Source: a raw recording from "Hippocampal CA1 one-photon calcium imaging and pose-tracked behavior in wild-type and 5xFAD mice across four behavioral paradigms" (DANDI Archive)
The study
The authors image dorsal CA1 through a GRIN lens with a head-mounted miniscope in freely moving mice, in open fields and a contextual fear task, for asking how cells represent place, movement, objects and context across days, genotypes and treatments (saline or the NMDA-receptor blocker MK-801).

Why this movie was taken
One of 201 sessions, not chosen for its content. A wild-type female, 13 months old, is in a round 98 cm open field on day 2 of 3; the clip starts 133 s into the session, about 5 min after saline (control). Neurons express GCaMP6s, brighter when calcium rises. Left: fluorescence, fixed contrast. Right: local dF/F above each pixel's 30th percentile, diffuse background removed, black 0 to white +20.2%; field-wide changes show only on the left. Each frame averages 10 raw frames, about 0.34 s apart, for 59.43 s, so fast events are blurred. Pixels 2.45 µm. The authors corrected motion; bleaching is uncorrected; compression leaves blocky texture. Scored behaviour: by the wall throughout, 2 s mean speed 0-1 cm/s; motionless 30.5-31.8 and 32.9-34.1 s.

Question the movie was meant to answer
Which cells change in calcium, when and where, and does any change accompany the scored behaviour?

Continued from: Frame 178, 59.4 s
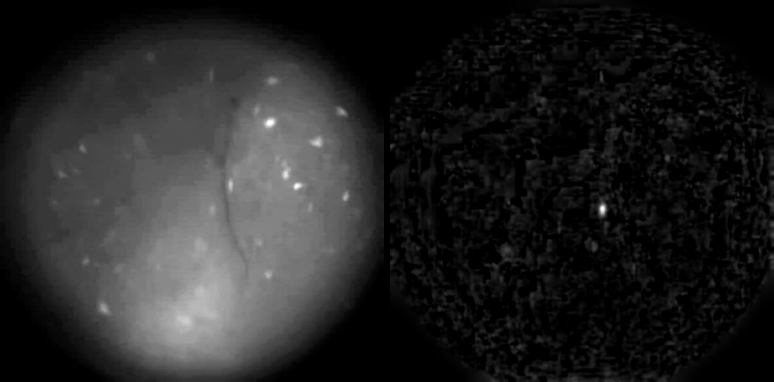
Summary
CA1 pyramidal cells fire in sparse, changing sets. Spiking lets calcium in and brightens GCaMP6s; when spiking stops, calcium is cleared and the soma dims over about a second or more. A broad episode was ending as the clip began. Three somata fired together at 10.1 s and fell by 11.4 s, and the same three switched on again in sequence at 13.8–14.8 s. Broader waves peaked near 18, 22–24, 29 and 35 s, with lulls between them, and recruitment was broadest of all at 41.3–42.6 s. Several somata recovered from near baseline, so they fired separate bouts. From 45 s fewer cells were active, and the field was almost quiet at 55.1–58.4 s before one soma, already active at the start, lit up again. Staggered, opposing changes among sharp neighbours point to cell-specific firing within periods of probably shared drive. Diffuse glow rose with the waves and returned to the same floor between them. The image stayed in register and the vessel kept its width, so focal shift and bleaching explain little of this.

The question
The movie answers this partly. Which cells change, when and where is clear for compact somata, mainly between the vessel and the central group (14.8, 21.2, 39.6, 41.6–43.3 s). It is less clear for elongated or blurred sources across the vessel and at the lens edge. No consistent link to the scored pauses appears: activity had mostly subsided before the first (30.2–30.9 s), one central soma stayed raised through both, and a lens-edge source switched on within the second (33.9 s). Slight movement does show a link. About twice as many sources were raised in the 2 s bins where mean speed registered 1 cm/s as in those reading 0, and no shift of the speed record in time matched activity better. The largest wave fell at 40–44 s, when she stirred, and activity then shrank through the still last 15 s. Waves near 4, 18, 21 and 29 s came at zero speed, so movement is not required. Speed rounded to 1 cm/s and 0.34 s averaging leave cause and order open, and place coding cannot be assessed.

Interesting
1. Three somata beyond the vessel were raised together at 10.1, 14.8, 18.1, 21.5 and 40.6–42.6 s, more often than any other trio among the 19 sources compared and about three times the overlap expected if their records were shifted at random. They could be an assembly sharing input. Confidence is moderate; the trio was picked after seeing the movie, and three excitable cells joining every broad wave would look similar. Extract traces across the session and compare their co-activity with data shuffled within waves.

2. Recruitment tracked slight movement. In this mouse's day 3 recording, raised sources went from a handful while she sat still to about 40–55 around the time she walked; one other saline mouse showed the same tendency and another did not. In head-fixed mice, whisker-pad movement during immobility accompanies raised theta power, fewer ripples and higher firing in about half of place cells (PMC13400744), so arousal is a plausible cause. Confidence in the link is moderate, in its cause low. The 5–7 s spacing of waves is only weakly regular. Test against head acceleration, pupil or whisking, and calcium-independent fluorescence.

3. The brightest soma beyond the vessel shows little dF/F at most times and rises only to about 10% near 22.5 s. Its raw image is at the display ceiling, so only the dF/F panel can show this. It could be weakly active, strongly expressing, unhealthy or tonically active, since a percentile baseline hides steady calcium. I am fairly confident of the modest rise, not its cause. Track it across days and behaviours, then check nuclear GCaMP and interneuron markers histologically.

